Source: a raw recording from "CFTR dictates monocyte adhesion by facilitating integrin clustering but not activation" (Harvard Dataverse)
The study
The authors ask how the chloride channel CFTR, mutated in cystic fibrosis, affects integrin-dependent monocyte adhesion. Flow-chamber recordings were made on three experiment days, with or without the chemokine CCL2 and with 0, 10 or 50 uM CFTR inhibitor.

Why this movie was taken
It is one of many fields recorded to compare these conditions, not chosen for what it shows. Here CCL2 is present and the cells were treated with 10 uM CFTR inhibitor (compound and timing not recorded); no addition during the movie is recorded. The paper describes a chamber coated with P-selectin and ICAM-1. Monocyte source is not recorded for this assay (human blood elsewhere in the study). Greyscale is transmitted light with DIC-like relief; nothing is fluorescently labelled, so integrins cannot be seen. Dark bands at top and bottom appear to be channel walls. Flow is right to left (inferred). Single panel, 512 x 512 px, about 0.97 um per pixel (inferred); 30 raw frames, 0.1 s apart (inferred), 0 to 2.9 s, fixed contrast, no registration. 'Adherence' names the assay, not each cell's behaviour. Shear stress and time since flow began are unknown; cell density varies between fields.

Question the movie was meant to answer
Under flow with CCL2 and 10 uM CFTR inhibitor, which monocytes stay in place and which move, and how?

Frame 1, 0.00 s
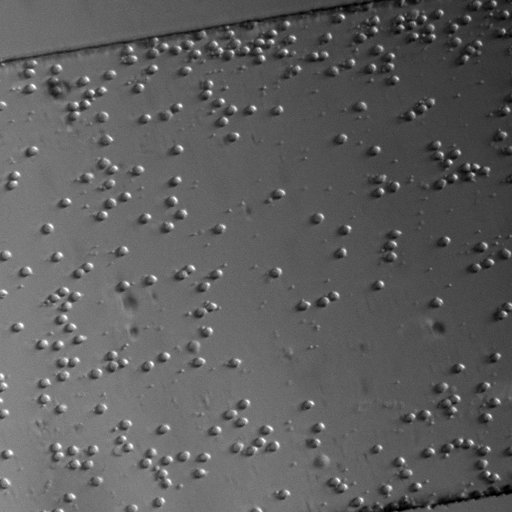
Monocytes lie on the floor of a flow chamber that stands in for an inflamed vessel wall. Coated P-selectin captures passing cells through PSGL-1 on their microvilli, with bonds that form and break fast enough to let a cell roll under shear. Coated ICAM-1 is the ligand for the β2 integrins LFA-1 and Mac-1. In leukocytes generally, a chemokine such as CCL2, acting here through CCR2, signals within seconds to extend these integrins and raise their affinity, converting rolling into arrest. The experiment asks whether partly blocking CFTR with 10 µM inhibitor disturbs that conversion, so the informative behaviour is which cells hold against the flow and which roll, creep or detach.

At this moment a couple of hundred monocytes are already on or near the substrate, most in the same sharp focus. Nearly all are round and compact rather than flattened or polarised, as expected of rolling or recently arrested cells. Many sit in pairs, short chains and loose groups, perhaps because bound cells slow or capture followers, though chance crowding could contribute. A few blurred cells probably lie at another height, possibly in the stream. Small particles beside some cells could be platelets or fragments. One frame cannot separate rolling from firm adhesion.

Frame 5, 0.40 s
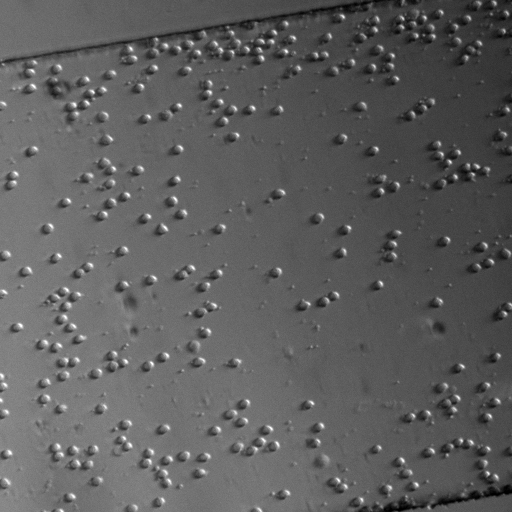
Most monocytes hold their positions against the flow, while a minority slip downstream, so bonds in this population differ in how well they resist the same shear. The clearest mover, a lone cell below a loose group, shifts about 6–7 µm, most of it in the first 0.2 s, looks briefly smeared and then slightly pointed, and slows to well under 1 µm per 0.1 s. That jump and braking suggests load-bearing bonds at its trailing side broke and others caught it, perhaps selectin tethers or weakly engaged integrins, which cannot be told apart here.

About fifteen others, scattered across the floor, advance only 1–3 µm, roughly parallel to the walls. At a few µm/s they are creeping or rolling very slowly on adhesive contacts. Stationary cells are consistent with integrin arrest, but 0.4 s could also be a selectin pause, and a CFTR effect cannot be judged without the untreated comparison.

The blurred cells I thought might be in the stream did not move, so they are probably attached, perhaps on another surface.

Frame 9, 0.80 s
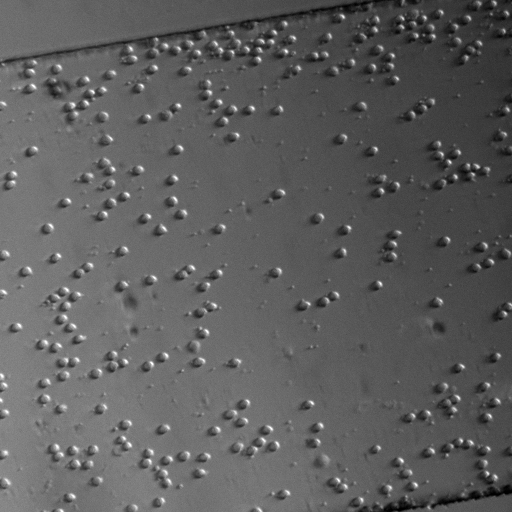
Most monocytes again resist the flow without visible displacement, now for a second 0.4 s. That makes brief selectin pauses a less likely explanation for so many cells, although several P-selectin tethers sharing the load could still hold one this long. A small set keeps creeping downstream by roughly 1–3 µm. The largest shifts, 3–4 µm, belong to a cell at the downstream edge and one near the upper wall, at about 7–10 µm/s; a cell in the mid-upper field moves nearly as far, and the cell that jumped earlier has advanced only about 1 µm more. Such slow movement suggests bonds breaking at the trailing side while others still hold, whether by rolling or by slipping.

Neighbours do not share one fate: two or three cells at the head of a loose chain and one close pair advance together, while cells beside them stay put. Local flow is probably similar there, so differences in bond number or integrin engagement are likely, with contact perhaps coupling the co-movers. No monocyte clearly arrives or detaches.

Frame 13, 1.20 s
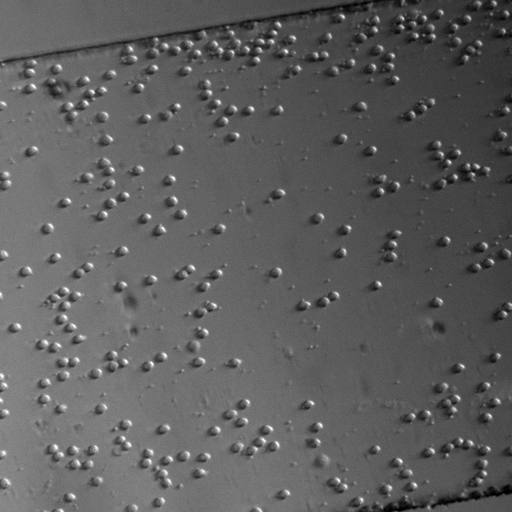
A small fraction of monocytes now travels faster than the earlier creepers, although most still bear the drag without moving, for a third 0.4 s. The fastest sits near the lower wall: it creeps until 0.9 s, smears at 1.0 s, covers about 9 µm in the next 0.1 s and is sharp again by 1.2 s, about 14 µm downstream on the far side of the cell it had sat beside. That neighbour gives way by only 2–3 µm. The sequence suggests that most of its bonds failed together and others caught it as it passed.

A close pair at the downstream edge advances about 4–8 µm, gaining speed after 0.9 s. One member gets ahead of the other, so the two are neither rigidly joined nor equally held. A cell near the upper wall covers about 7 µm, nearly half of it in one 0.1 s step. Bonds are probably turning over in these cells, as in selectin-supported rolling, but in bursts rather than evenly; spin is not resolved, so sliding remains possible.

About ten others creep 1–2 µm beside fixed neighbours. The mobile cells probably lack enough engaged integrin to arrest; whether CFTR inhibition contributes cannot be told here.

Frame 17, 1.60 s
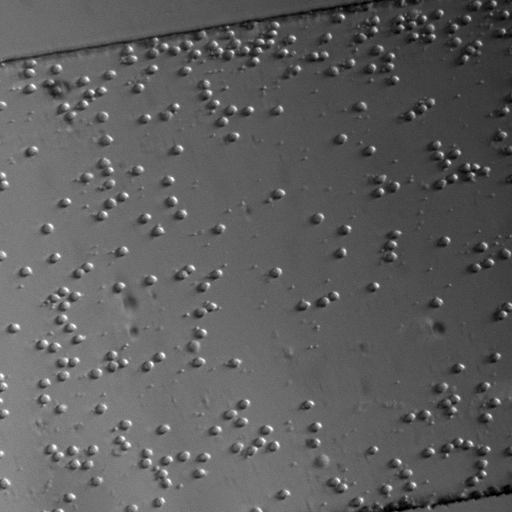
The downstream-edge pair slows but does not stop: each cell advances about 3 µm in 0.4 s, after 4–8 µm in the previous interval, and most of that comes early. New or stronger bonds probably now carry more of the drag. Integrin engagement could do this, but so could a transient cluster of P-selectin tethers, and the pair is still creeping.

Most monocytes have now held against the flow for 1.6 s, increasingly favouring multivalent attachment, probably with integrin support. In a chain below the upper wall, the leading cell slips about 3 µm, mostly after 1.3 s, while the cell behind it stays put. The gap between them widens, so their contact does not hold the leader back. A lone mid-field cell creeps a similar distance, showing that slow slipping needs no neighbours.

The cell that slipped past its neighbour near the lower wall creeps a further 3–4 µm, slowing as it goes, so its new bonds brake it without arresting it. No capture or clear detachment from the floor is visible.

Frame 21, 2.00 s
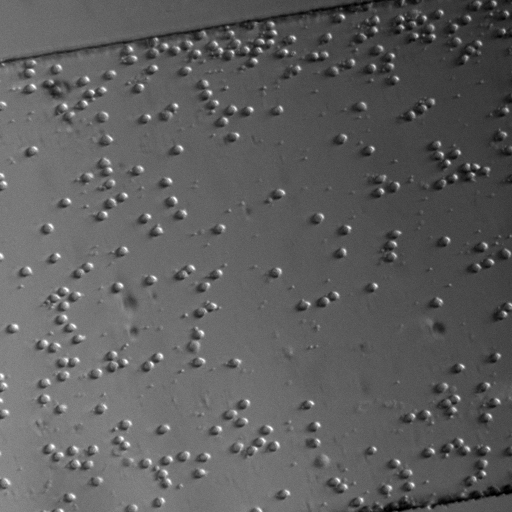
One monocyte abruptly loses most of its hold, the fastest slip so far in this movie. It sat beside another cell near the lower wall and was already creeping, about 1.5 µm between 1.6 and 1.9 s. By 2.0 s its place is empty and a blurred cell lies nearly 20 µm downstream. This is almost certainly the same cell, and it moved at about 190 µm/s, over ten times the average speed of the earlier rollers, so few if any bonds were restraining it. The blur fits fast motion during the exposure or lifting from the focal plane. Its creep beforehand suggests a small set of bonds was already turning over under load; the last of them, selectin or integrin, probably failed together. Its neighbour stays put, so the failure was cell-specific. Whether the cell has left the floor cannot be told from this frame.

Other mobile cells remain tethered: one near the upper wall and one in a chain near the lower wall slip about 4–6 µm, and about twenty creep 1–3 µm. Most hold without visible movement, consistent with multivalent adhesion. One such failure cannot be attributed to CFTR inhibition.

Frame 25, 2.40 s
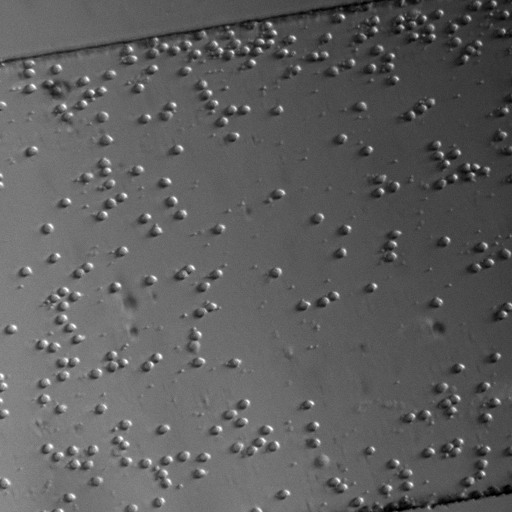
The monocyte that slipped near the lower wall has been caught again. It is sharp by 2.1 s and has crept only about 2 µm further by 2.4 s, so a slip of nearly 20 µm ended within about 0.1–0.2 s. New tethers, probably P-selectin, must now carry its drag; integrins could contribute, and the brief blur fits a cell momentarily freed or simply moving fast. Its stop without a touching neighbour suggests the coated floor itself can brake a slipping cell.

The largest slip now is in a cluster near the upstream end of the lower wall. One cell moves about 9 µm, some 7 µm of it in the single 0.1 s step to 2.2 s, and ends up against two cells that stay put. Contact with them may help stop it, or fresh substrate bonds may have formed there by chance.

About fifteen others creep 1–3 µm, and the downstream-edge pair is still leaving the view slowly. Most monocytes still hold, so mobility remains confined to a weakly anchored minority.

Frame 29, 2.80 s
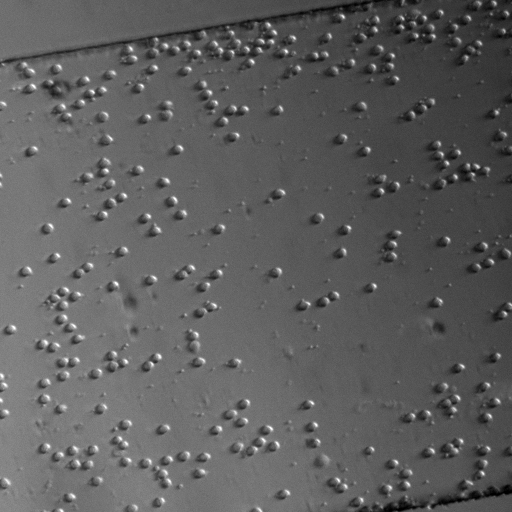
Load-bearing bonds fail abruptly in a few monocytes while most hold. Near the downstream end of the upper wall, a cell beside another creeps only 1–2 µm up to 2.6 s, smears at 2.7 s and by 2.8 s lies 6–7 µm further on, still close to its fixed neighbour. In a pair further upstream, one cell creeps about 2 µm, then slips about 3 µm in the last 0.1 s and looks smeared, as expected if it moved during the exposure, while its partner holds. These hesitations and jumps suggest a few tethers carried the drag and then broke; this frame cannot show whether new bonds stop either cell.

A cell near the upstream edge had held almost still until 2.4 s, then travels about 9 µm, nearly all by 2.7 s, and has almost stopped by 2.8 s. A long hold therefore does not guarantee stable arrest, and a slipping cell can be braked again within about 0.3 s.

Roughly ten scattered cells creep 2–4 µm. No clear detachment is seen. After 2.8 s, most monocytes still hold, which favours multivalent, probably integrin-supported adhesion despite the inhibitor. Whether CFTR inhibition enlarges the mobile minority requires the untreated and 50 µM fields.

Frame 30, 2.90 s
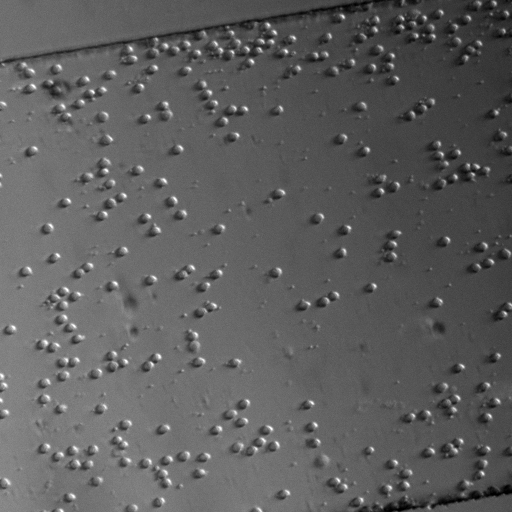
Bonding has checked one of the two upper-wall slips seen at 2.8 s but not clearly the other. The cell nearer the downstream end of that wall moves less than 1 µm further and stays against its fixed neighbour, so substrate bonds, perhaps helped by that contact, now carry its drag; whether they are P-selectin tethers or integrins cannot be seen. The slipping cell of the pair advances another 3 µm, as fast as in the step before, while its partner still holds. It looks sharp again, which may mean it slowed just before this exposure, but the movie ends too soon to show an arrest.

A lone monocyte slightly further from the wall moves about 2.5 µm, roughly 25 µm/s, without touching a neighbour. Near the lower wall, the cell that slipped past its chain earlier shifts about 2 µm; nearly all others move less than 1 µm. No clear detachment is visible.

The movie therefore ends with most monocytes held throughout and a minority slipping intermittently. Adhesion remains substantial with 10 µM inhibitor and CCL2, but 2.9 s cannot establish lasting integrin arrest, or a CFTR effect without matched controls.

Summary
These monocytes are held against flow by two bond systems: short-lived P-selectin–PSGL-1 tethers that permit rolling, and β2 integrin–ICAM-1 bonds, which chemokine signalling strengthens by activating and clustering the integrins (PMC13685610). About 250 cells were already bound at 0.00 s. About four in five moved less than 0.5 µm through 2.90 s, staying round and compact, so their bonds together exceeded the drag; integrin support is likely but unseen.

About 45 cells moved downstream by roughly 2 µm or more. Several crept at about 3–5 µm/s, as expected if bonds turn over while others hold. Others paused and jumped. A cell near the lower wall slipped about 14 µm by 1.20 s and kept advancing. Another crept until 1.90 s, slipped nearly 20 µm by 2.00 s, and was caught by 2.10 s. A cell near the upstream edge held until 2.40 s, slipped about 9 µm and almost stopped by 2.80 s. Of two slips near the upper wall at 2.80 s, one was checked by 2.90 s and one was still advancing. The downstream-edge pair slowed by 1.60 s, then travelled almost out of view. I saw no confirmed lasting detachment.

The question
The movie answers this partly. It shows clearly which cells stay: most, across the whole floor, alone or in groups (compare 0.00 and 2.90 s). It also shows which move: a scattered minority, often beside fixed neighbours, by slow creeping (0.00, 0.80, 1.60 s) or abrupt slips (1.00–1.10, 1.90–2.00 and 2.40–2.90 s). Cells resolve poorly, so rolling and sliding cannot be separated. Holding for 2.9 s does not prove integrin arrest, but same-day fields without CCL2 make it more likely: in three of them (two without inhibitor, one at 50 µM) over 80% of cells moved downstream, by a median of 7–8 µm in 2.9 s, against about 15% of cells followed throughout here. Time since flow began is unknown, and two other CCL2, 10 µM fields had 27% and 67% moving, so one field cannot stand for the condition. Adhesion remains substantial here; whether CFTR inhibition enlarged the mobile minority needs matched 0 and 50 µM fields with CCL2.

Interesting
Mobility seems to persist in individuals. A mid-field cell creeps about 10 µm through 0.00, 0.80, 1.60, 2.40 and 2.90 s, while many neighbours never move. Stable differences in integrin activation or clustering, PSGL-1, or local coating could explain this. I am fairly sure of the persistence, not its cause. Tracking for minutes, then staining for active and clustered β2 integrin and PSGL-1, would test it.

Fast slips can end in recapture (1.90–2.10 s), perhaps by P-selectin tethers. Confidence in the recapture is high, in the bond type low. Faster imaging with P-selectin or β2 blockade during flow could identify the catching bonds.

Some slips end beside stationary cells, as in the lower-wall cluster by 2.40 s and at the downstream end of the upper wall by 2.90 s. Bound cells might act as brakes by contact or by sheltering followers from flow. Confidence is low, since the recaptured cell stopped without a touching neighbour and other cells slipped past theirs (1.20 and 2.00 s). Comparing stopping positions with random expectation at several cell densities would test this.

